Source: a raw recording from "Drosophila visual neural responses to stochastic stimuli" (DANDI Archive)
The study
The authors alter ion channel expression in single cell types of the fly's motion-detection circuit and ask how input timing sets the speed tuning of the direction-selective T4 (light-edge) and T5 (dark-edge) cells.

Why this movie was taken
It is one of many recordings, not chosen for what it shows, and may be uneventful. Its label indicates a genetic control: a cac RNAi transgene with no target cell type. A living female's optic lobe is imaged by two-photon (930 nm); T4 and T5 carry GCaMP6f, brighter when calcium rises. Left: fluorescence, fixed contrast. Right: dF/F against each pixel's 25th percentile in this clip, -46% (black) to +372% (white), dim pixels damped. The clip covers 0 to 59.69 s, the start of a longer recording: 195 frames, each averaging 4 raw frames (about 0.31 s), assuming 13 Hz (the series header says 3 Hz, taken as an error). Smoothed and enlarged 2x; scale and orientation unknown. The session included sine-wave gratings, but what was shown in this clip is not stored. Black margins and jumps can come from motion correction; horizontal stripes or uniform flicker are probably stray stimulus light.

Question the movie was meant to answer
How does T4 and T5 calcium behave over time during visual stimulation in a control fly?

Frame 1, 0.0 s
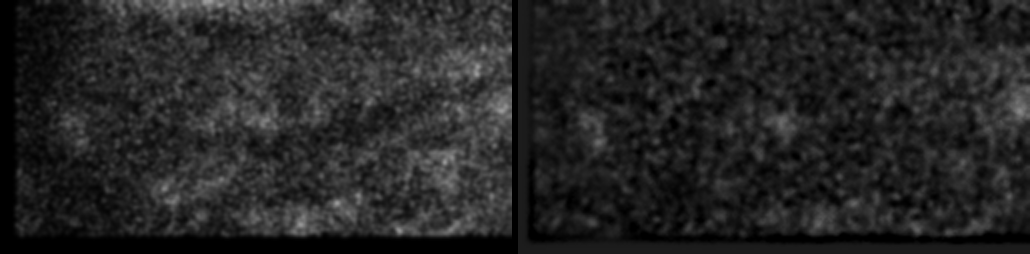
T4 and T5 are the first strongly direction-selective cells in the fly's visual pathway. Known anatomy puts T4 dendrites in the medulla and T5 dendrites in the lobula, with each cell's axon ending in one of four lobula plate layers according to its preferred direction. Each dendrite samples neighbouring points in visual space through excitatory and inhibitory inputs with different time courses, so the cell depolarises most when an edge moves its preferred way at a suitable speed. Calcium then enters and GCaMP6f brightens. The study alters channels such as cac, the presynaptic voltage-gated calcium channel, in single cell types to shift input timing. Here the RNAi has no driver, so the circuit should be intact and give the reference response.

At this moment most of the labelled neurites sit near their resting calcium. Dim, grainy fluorescence fills the neuropil with a few brighter patches, which may reflect denser processes or more indicator as much as activity. Relative to baseline, only small patches are modestly raised, including one mid-field, shown in the close-up, and one at the field's edge. These could be weak local activity, but one frame cannot separate that from noise. Single cells and lobula plate layers cannot be resolved, nor can T4 be told from T5.

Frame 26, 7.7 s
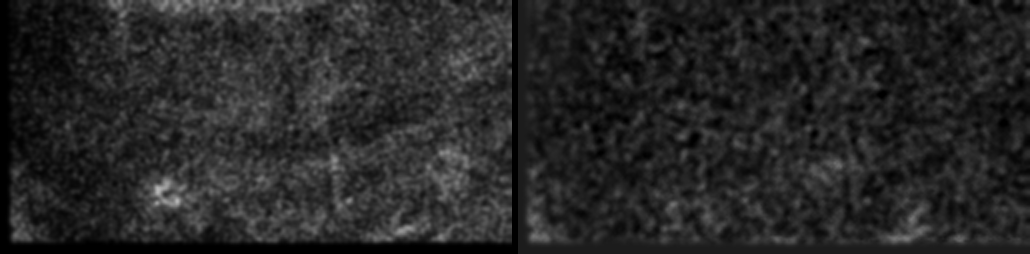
T4 and T5 stay close to resting calcium over these 7.7 s, with no rise that spreads across the neurites or lasts. The slightly raised patches in the first frame are gone by 1.2 s. GCaMP6f could decay that fast, but the resting fluorescence pattern changes at the same step and a compact bright structure becomes clearer, so the tissue probably shifted slightly in depth; those patches are weaker evidence of activity than I first suggested. That structure then stays bright yet barely shows in dF/F, as expected of a dense bundle of processes or high indicator level rather than a calcium response.

At 7.7 s small patches are mildly raised in the lower neuropil, while thin streaks come into view in fluorescence. A few terminals may be weakly active, but movement of neurites into the plane fits as well, and edge brightening is suspect for the same reason. The quiet could mean no effective motion stimulus, though the stimulus here is unknown.

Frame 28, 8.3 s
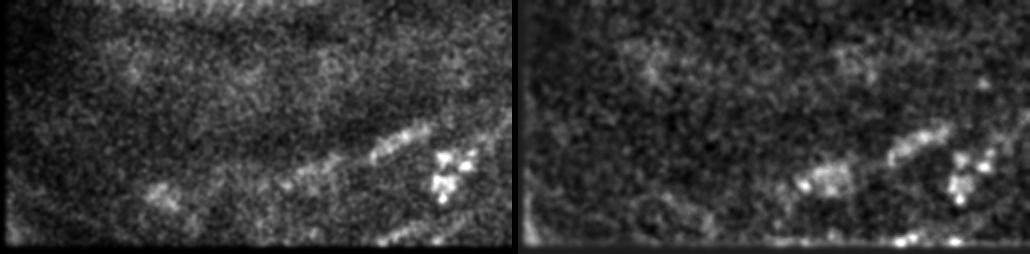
A subset of T4/T5 neurites now shows a steep calcium rise, the first convincing response in this clip. Stretches of an oblique band and a cluster of small spots farther along are already up together at 8.0 s, and by 8.3 s the band is about half as strong again and the cluster more than twice as strong, while weaker patches higher in the neuropil join. The likely cause is effective motion drive: depolarised cells admit calcium through voltage-gated channels. The band could be axon terminals in one lobula plate layer, which share a preferred direction, and the spots boutons or neurites cut across, but neither can be identified here.

The near-joint rise means that cells spread over much of the neuropil were driven almost together, rather than one place after another. Stray light would not pick out these structures, and the compact bright structure stays steady, which argues against a large depth shift, though a small one remains possible. The mild rise at 7.7 s lay partly where the band then lit up, so it may have been the response starting.

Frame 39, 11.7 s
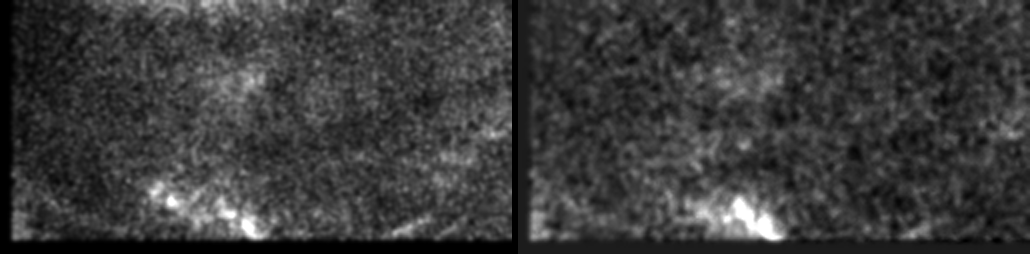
The first T4/T5 response ends piece by piece, and a travelling response then begins. The band stretch nearest the cluster dims by 8.9 s while neurites just beyond the cluster brighten. The cluster has largely faded by 9.8 s, but the stretch farther from it stays high until 10.2 s, and a patch higher in the neuropil climbs from 8.6 s to a peak at 10.2 s and is gone by 11.1 s. GCaMP6f falls by half in about 0.4 s at fly larval nerve terminals (PMC4846379), so these neurites probably kept receiving input rather than fading passively.

At 10.8 s a patch rises on the far side of the compact bright structure, at the opposite end of the neuropil from the cluster. The active spot has moved toward that structure by 11.1 s, lies beside it at 11.4 s and is past it by 11.7 s, where spots climb several-fold. These steps, about a tenth of the imaged width per frame, suggest a stimulus crossing retinotopically arranged cells in turn. The dark surround also brightens over these seconds, probably stray stimulus light, so a light edge may be filling the screen.

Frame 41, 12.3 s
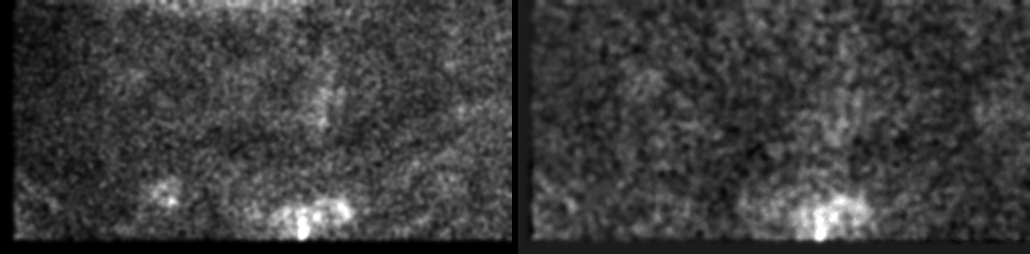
The calcium response passes from one group of T4/T5 neurites to the next, moving steadily away from the compact bright structure. At 12.0 s the active stretch extends well past the spots that were brightest at 11.7 s, and by 12.3 s its leading end has advanced again while the trailing stretch has dropped to a modest glow. New neurites are probably depolarising at the front while calcium is cleared and GCaMP6f decays behind.

The compact structure holds its place, so sideways tissue motion cannot explain the advance, although depth shifts may alter individual spots. A weaker patch higher in the neuropil appears at 12.3 s, displaced the same way from the one at 11.7 s. These may be two retinotopic arrays, perhaps dendrites and axon terminals, following the same place in visual space. A travelling edge or bar would fit better than a full-field grating, but the stimulus remains unknown.

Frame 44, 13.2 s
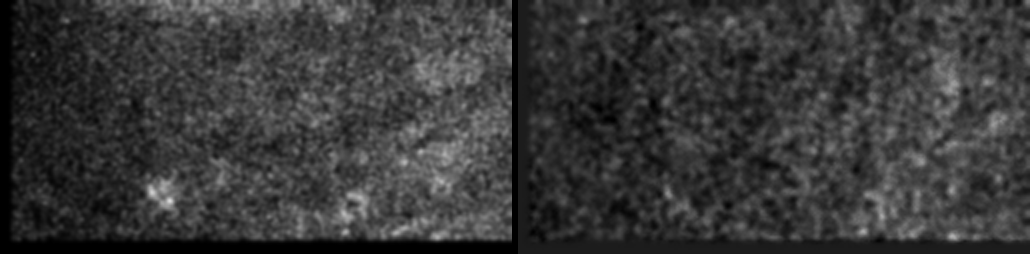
The second T4/T5 response keeps advancing in its direction of travel but weakens sharply. At 12.6 s the trailing neurites, among them the brightest spot at 12.3 s, are back near baseline, while two compact spots at the leading end peak. By 12.9 s these have fallen by about half and weaker spots appear farther along; by 13.2 s only faint, diffuse elevation remains, reaching farther still in the same direction both among the lower neurites and in the upper neuropil. The stimulus has probably moved on to cells that are less responsive or lie outside this plane, leaving calcium to be pumped out behind it. Halving within one frame is only slightly faster than GCaMP6f's half-decay of about 0.4 s at fly larval terminals (PMC4846379), so little or no depth shift is needed to explain it.

A separate patch, higher and on the far side of the compact bright structure, rises briefly at 12.6 s and is nearly gone by 12.9 s. If real activity, this distant response means a single edge crossing one retinotopic array is too simple.

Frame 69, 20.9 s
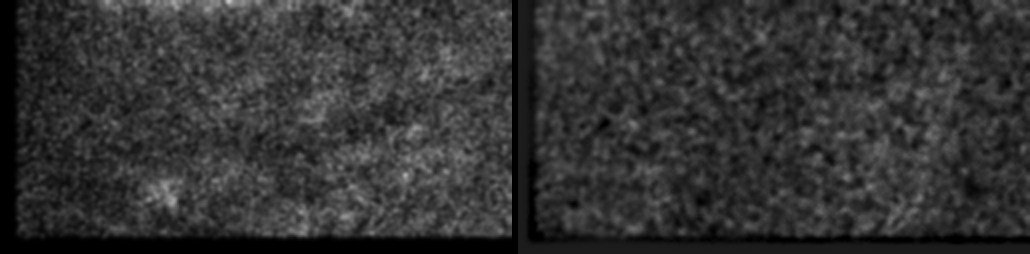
The travelling T4/T5 response reaches the far end of the neuropil, the cells return to rest, and a weaker calcium response then comes and goes in place. At 13.5 to 13.8 s, next along the sweep's path, spots at the site of the first response's cluster rise several-fold; they are near baseline by 14.5 s. A correction gap hides part of the opposite side, but the compact bright structure holds its place. Little stands out at 15.7 s. From 16.0 to 19.7 s a patch higher in the neuropil stays raised in one place, while lower neurites flare at 16.6, 18.5 and 19.7 s in changing spots, the last compact. A small spot at the field edge follows at 20.3 s, and all are near baseline at 20.9 s.

The upper patch outlasts GCaMP6f decay after a brief input, so its cells probably received sustained or repeated drive. The lower neurites suggest short bursts in different cells, without a clear direction. The light offset in the dark surround stays high until about 21 s, so the screen probably stayed bright meanwhile. The compact structure is also dimmer at 20.9 s, so a depth shift may exaggerate the final loss.

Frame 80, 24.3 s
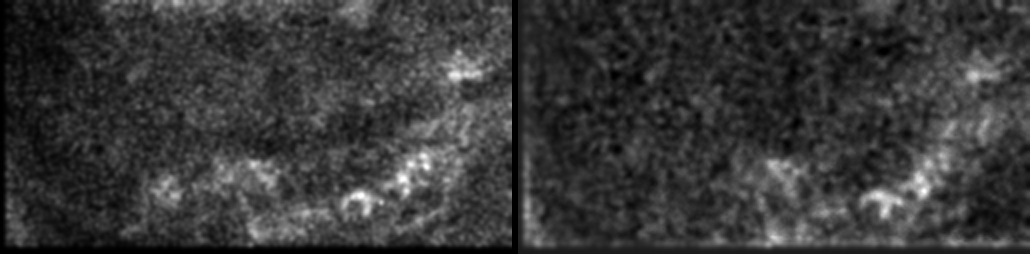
T4 and T5 go from near rest to a much stronger, spatially ordered response. From 21.8 to 23.1 s a small group of lower neurites, near the site of the first response's cluster, is modestly raised, then fades. At 23.4 s a patch rises on the far side of the compact bright structure; activity spreads diffusely around that structure at 23.7 s and lies past it at 24.0 and 24.3 s. This follows the second response's path at a similar or slightly faster pace, so a stimulus is probably recruiting retinotopic neighbours in turn again. Well ahead of this front, an oblique chain of bright spots rises steeply from 24.0 s and an upper patch from 23.7 s, so another set of cells is driven at the same time. The chain could be axon terminals in one lobula plate layer, sharing a preferred direction.

The light offset in the dark surround is now falling, whereas it rose during the second response, so a dark edge may be crossing. T5 responds to moving dark edges and T4 to light ones (PMC5582866), but they cannot be told apart here. The correction margins shift slightly, so depth change may sharpen individual spots.

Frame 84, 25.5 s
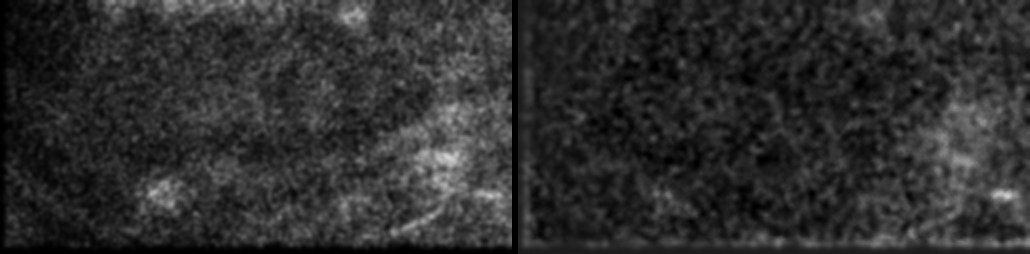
The strong T4/T5 response peaks and then clears in order, with active neurites again lying progressively farther from the compact bright structure. The patch nearest that structure is gone by 24.6 s, while the oblique chain stays bright and a weaker parallel band rises beside it. At 24.9 s the chain's nearer end has dimmed as the second band peaks. By 25.5 s both are near baseline, leaving a diffuse glow toward the chain's far end and one small bright spot beyond it.

This repeats the second episode's direction, so a stimulus probably crossed the same retinotopic map again. Calcium is cleared in cells it has passed as others are driven. The two bands could be neighbouring lobula plate layers, or terminals beside dendrites.

The compact structure holds steady, so calcium entry is probably the main cause of the chain's brightening. Still, individual spots change shape between frames, and the thin curved process bright in fluorescence is only weakly raised in dF/F, so small depth shifts remain likely.

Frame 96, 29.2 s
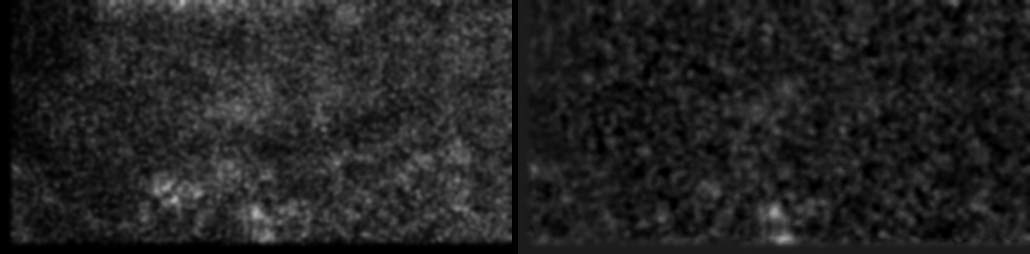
T4 and T5 return to near rest after the strong response, and a small new group then begins to rise. The small bright spot has gone and the diffuse glow beyond the chain has mostly faded by 26.2 s, which fits calcium clearance once drive ends or moves out of the plane. A modest patch near the chain's former position sharpens at 27.4 s and is lost by 28.0 s. It could be a few terminals driven briefly, but the thin curved process also disappears by 26.8 s and the resting texture keeps changing there, so movement through the plane explains it about as well.

At 29.2 s two adjacent spots near the compact bright structure rise clearly, on the side toward which earlier responses travelled. They may be the first neurites of another sequence. However, the compact structure changes shape in the same frame, and the spots lie close to the field edge, so a depth shift could have added to them.

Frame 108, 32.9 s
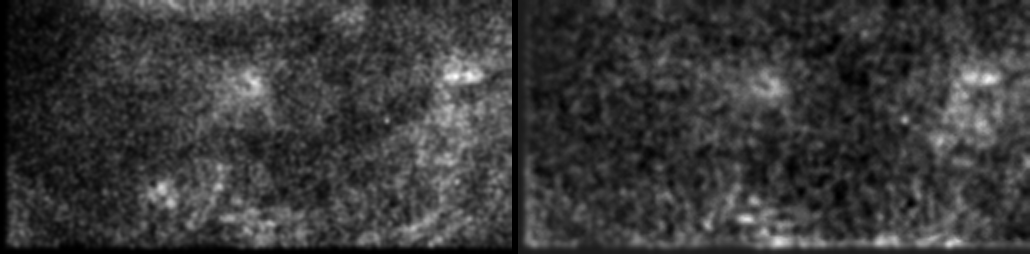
T4 and T5 stay near rest for about two seconds, then respond strongly from one field edge inward. The two spots raised at 29.2 s are gone by 29.8 s, so they did not begin the sequence I suggested. Spots return in nearly the same place at 31.7 s, probably the same neurites driven again or moved back into the plane.

At 32.3 s calcium signal rises at the field edge farthest from the compact bright structure. At 32.6 s a broad band just inside that edge is raised several-fold, and by 32.9 s the activity there has changed shape, with two intense adjacent spots, as the upper patch and several lower neurites brighten too. The edge responds first and the rest later, which suggests a stimulus entering the mapped part of visual space from that side, though three frames are thin evidence.

The compact structure holds its position, which argues against sideways movement. However, the thin curved process reappears with the rise, as in the 24 s response, so a depth shift may contribute. The light offset in the dark surround begins to rise again, so the screen is probably brightening.

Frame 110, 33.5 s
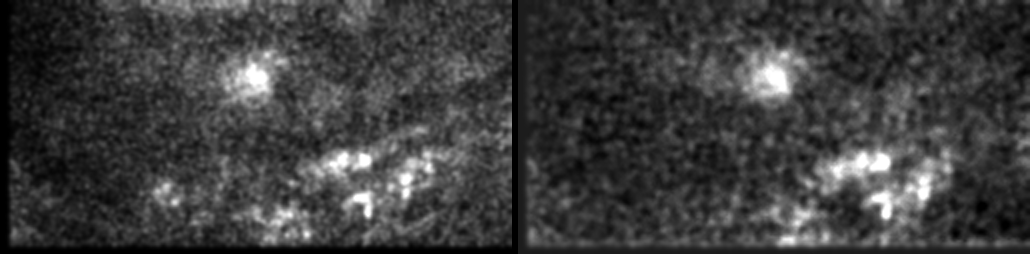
T4 and T5 calcium now sweeps back across the neuropil toward the compact bright structure, opposite to the second and 24 s responses. By 33.2 s the signal near the far field edge is weakening as spots rise along strands closer in. By 33.5 s the edge region is near baseline, and two roughly parallel groups, closer still, climb several-fold. This ordered handover is what a stimulus crossing the retinotopic map in reverse would give, and four other control flies of this dataset sweep in reverse at about the same time. Cells with the opposite preferred direction may be responding, and the two groups could lie in different lobula plate layers, but neither is established.

The upper patch grows steadily in place, so its cells probably receive sustained drive. The lower neurites peak at 33.2 s and partly fade, without joining the sweep. The compact structure stays put, which excludes simple sideways movement, although a depth shift could exaggerate the sharp new spots and the rapid loss at the edge.

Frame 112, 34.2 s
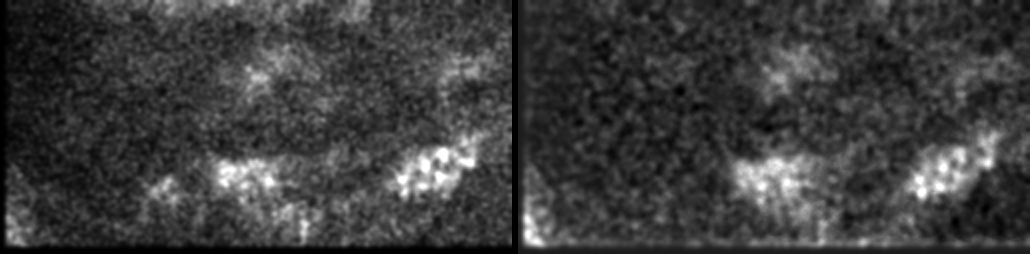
The active T4/T5 neurites now separate into a group that travels and a group that holds its place. The nearer group's calcium signal passes toward the compact bright structure: its bright spots at 33.5 s have dimmed by 33.8 s as neighbours closer in peak, and by 34.2 s the active stretch lies almost beside that structure. The farther group instead stays lit where it was, and its outer neighbours rise together at 34.2 s to form a dense cluster, overlapping the site of the first response's cluster. My reading at 33.5 s of both groups sweeping inward therefore holds only for the nearer one.

One stimulus may be driving two sets of cells, perhaps in different lobula plate layers, or two edges may be present. The inner optic chiasm reverses the anteroposterior order between medulla and lobula (PMC6797552), but the farther cluster travels too little to call for a reversed map.

The upper patch fades stepwise to a weak glow, so its drive has probably dropped, leaving calcium to be cleared. The thin curved process also disappears, so a depth shift may exaggerate the farther cluster. The bright far corner beyond the compact structure coincides with a margin change and is suspect.

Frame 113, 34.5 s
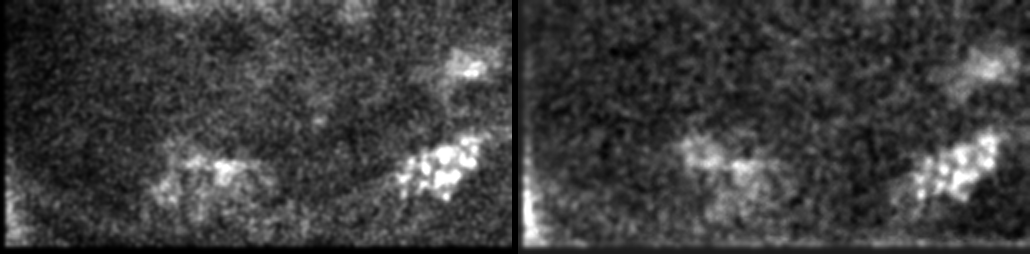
The gap between the two active T4/T5 groups widens because the nearer one travels on while the farther one holds its place. In the nearer group, the spots that were brightest at 34.2 s have largely dimmed, while a weaker stretch rises closer in, its leading end now level with the compact bright structure. Excitation probably still passes from neighbour to neighbour, but with weaker drive or fewer responsive cells in the plane. The farther cluster is at its most intense with its centre almost unmoved, so its cells are probably still being driven.

The upper patch has returned to baseline, while another, only faint at 34.2 s, brightens near the farther cluster. The near-simultaneous activity suggests a second array, perhaps dendrites or another lobula plate layer, representing a similar part of visual space, though a shared stimulus time alone could explain it. The compact structure holds its place, so sideways movement cannot shift one group and leave the other; a depth shift could still alter individual spots.

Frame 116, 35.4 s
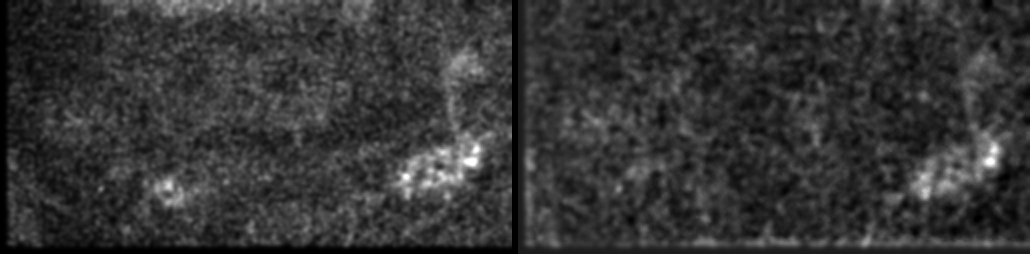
The inward-travelling T4/T5 response runs past the compact bright structure and dies out, while the farther cluster's calcium declines more slowly. At 34.8 s the nearer group's active stretch reaches just beyond that structure, with one intense spot. By 35.1 s this spot is gone, leaving a weak glow farther along the same path, and by 35.4 s only a trace remains near the noise. The stimulus may be leaving the part of visual space these cells sample, or driving fewer cells in the plane.

The farther cluster stays strong at 34.8 s and then weakens, with its outer end holding the most calcium at 35.4 s. Having been active for over a second, it probably received continuing drive that is now falling, last at its outer end. The nearby upper patch fades alongside it, consistent with shared stimulus timing.

A thin process between that patch and the cluster becomes visible at 35.4 s; it could be a connecting neurite, but its late appearance suggests a small depth shift.

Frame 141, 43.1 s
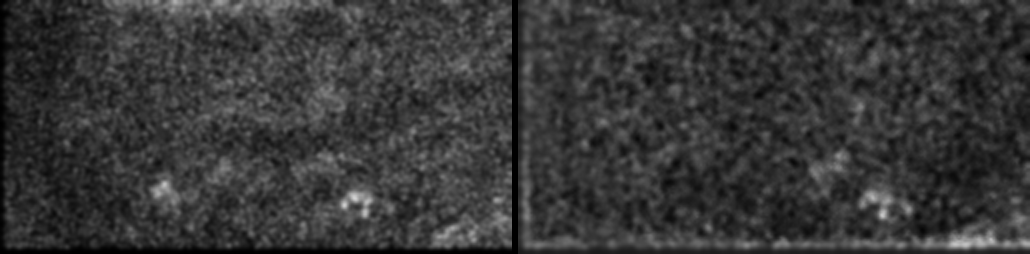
T4 and T5 finish the large response by shifting activity between the farther cluster and the upper patch beside it, then settle into weak, local calcium signals. At 36.3 and 36.6 s the cluster is mostly dark while the upper patch, down at 35.4 s, brightens again with its thin process and a diffuse glow beneath. At 37.2 s the cluster's spots climb once more, in nearly the same places, as the patch fades. Their cells were probably driven again. Patch and process rise together, so at 35.4 s I may have leaned too heavily on a depth shift: this could be a neurite filling with calcium as its cells are driven, although the plane may also have moved. All of it is near baseline by 37.8 s.

A small lower patch is weakly raised from 37.2 to 37.8 s, lost at 39.1 s and raised again at 39.4 s, probably from brief, repeated local input. It weakens at 40.6 s as neighbouring spots rise; both are near rest at 41.8 s, and the spots return from 42.5 s, strongly by 43.1 s, without a travelling sequence. The far lower corner also brightens at 43.1 s, possibly a new response, but it adjoins the correction margin.

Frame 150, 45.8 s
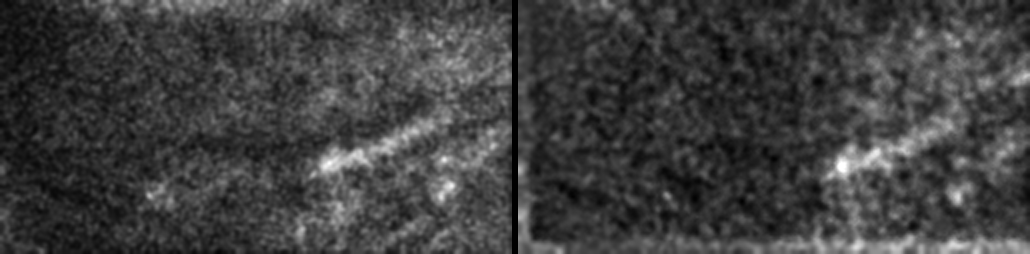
T4 and T5 go from brief, local signals to a strong response across the part of the neuropil farthest from the compact bright structure. The lower spots fade by 43.7 s, return alone in nearly the same place at 44.9 s and are lost by 45.8 s, so the same neurites were probably driven repeatedly. The far lower corner stays raised through 44.9 s as a thin strip beside the correction margin; it looks more like a process shifted into view than the new response I considered.

At 45.5 s an oblique band and a diffuse region above it rise together. By 45.8 s the diffuse glow has weakened and the highest calcium has moved to the band's inner end, toward the compact structure, while separate spots brighten outside it. This resembles the inward sweep at 33 s, so a stimulus may be recruiting retinotopic neighbours in that order again, but two frames are thin evidence. The compact structure holds its place, though the margins change at onset, so a depth shift may exaggerate the band.

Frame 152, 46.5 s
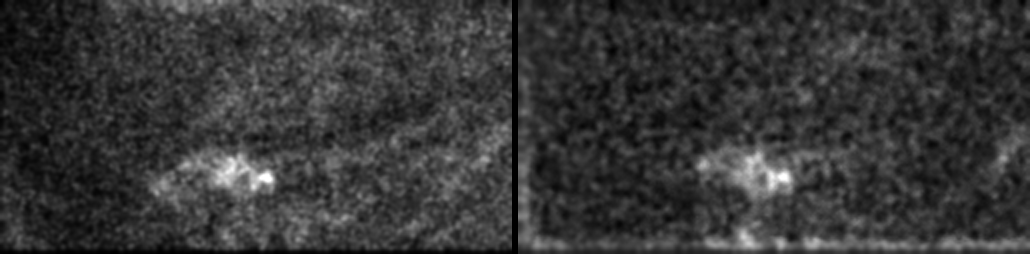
The T4/T5 response is now sweeping toward the compact bright structure, so the inward order I suggested from two frames at 45.8 s holds up. By 46.2 s the oblique band has lost most of its calcium signal except at its inner end, while neurites closer in begin to rise weakly. By 46.5 s that end is also near baseline, and a dense cluster reaching almost to the compact structure has climbed steeply. The earlier inward-travelling group followed a similar path at 33 to 34 s, so a stimulus is probably crossing the same part of the retinotopic map in that direction again, with cells depolarising ahead as calcium is cleared behind.

The diffuse upper region fades too, leaving a weak patch farther inward, perhaps a companion array. An intense spot in the lowest neuropil at 46.2 s gives way to a weaker one displaced inward, but both adjoin the correction margin. The compact structure holds its place, which argues against sideways movement; a depth shift could sharpen individual spots.

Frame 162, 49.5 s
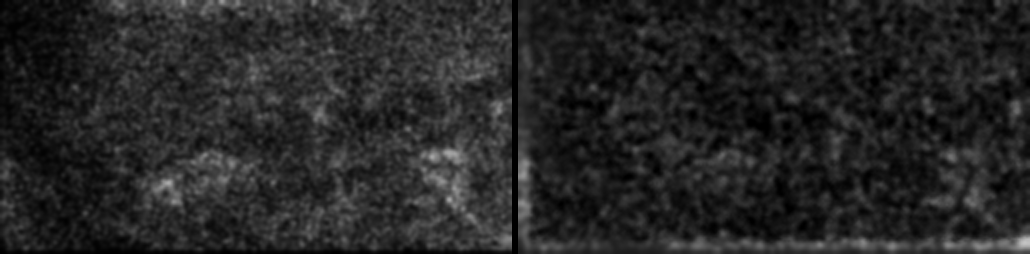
The inward-travelling T4/T5 response peaks beside the compact bright structure, passes it and ends, and most of the tissue returns toward resting calcium. At 46.8 s the cluster, now touching that structure, reaches the strongest signal of this sweep. By 47.1 s it has fallen to a diffuse glow while looped strands brighten on the structure's far side. By 47.4 s the highest calcium lies in a patch farther along the same path, and by 48.0 s that patch is near baseline. The sweep at 35 s ended in about the same place but more weakly, so the same stretch of map was probably crossed with stronger drive, or with more responsive cells in the plane.

The light offset in the dark surround falls away by 49.5 s, as in the 24 s response, so a dark edge may have crossed, now in the other direction.

The upper patch rises at 47.1 s and persists at 47.4 s, even though the thin curved process beneath it vanishes, so its cells were probably driven despite some depth shift. From 48.0 to 48.9 s only scattered lower spots, a faint strand and neurites at the field edge flicker. The branched processes at 49.5 s are barely raised in dF/F and are more likely neurites shifted into view.

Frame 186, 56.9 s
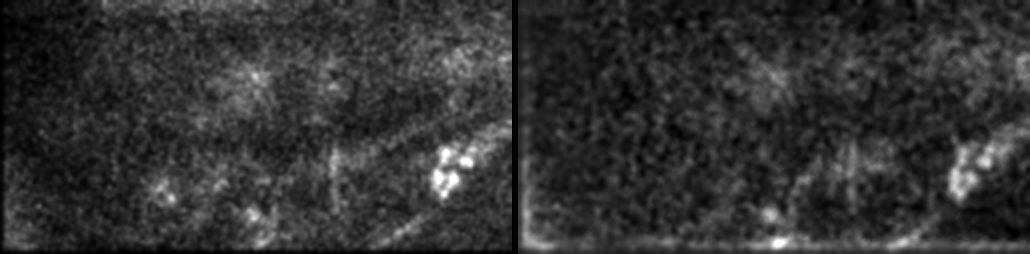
T4 and T5 rest for several seconds with brief local activity, then respond strongly in several places at once. A patch on the far side of the compact bright structure, faint at 52.0 s, is raised at 53.2 s, nearly gone at 54.5 s and back from 54.8 to 55.7 s, broader and slightly nearer that structure. Neighbouring or overlapping neurites were probably driven twice, since GCaMP6f would decay between the two rises.

By 56.9 s this patch is quiet, while a dense cluster near the opposite field edge, already up at 56.6 s, climbs several-fold, with a band running out to that edge. The spots could be boutons of co-driven axons. This pattern closely resembles the first response at 8.3 to 8.6 s, so largely the same neurites are responding, and a stimulus sequence has probably begun again about 48 s later. Whether the rest of the sequence follows cannot yet be told. The upper patch and lower neurites rise too. Thin processes appear, so a depth shift may add to the response, but the match with the first response argues against it as the main cause.

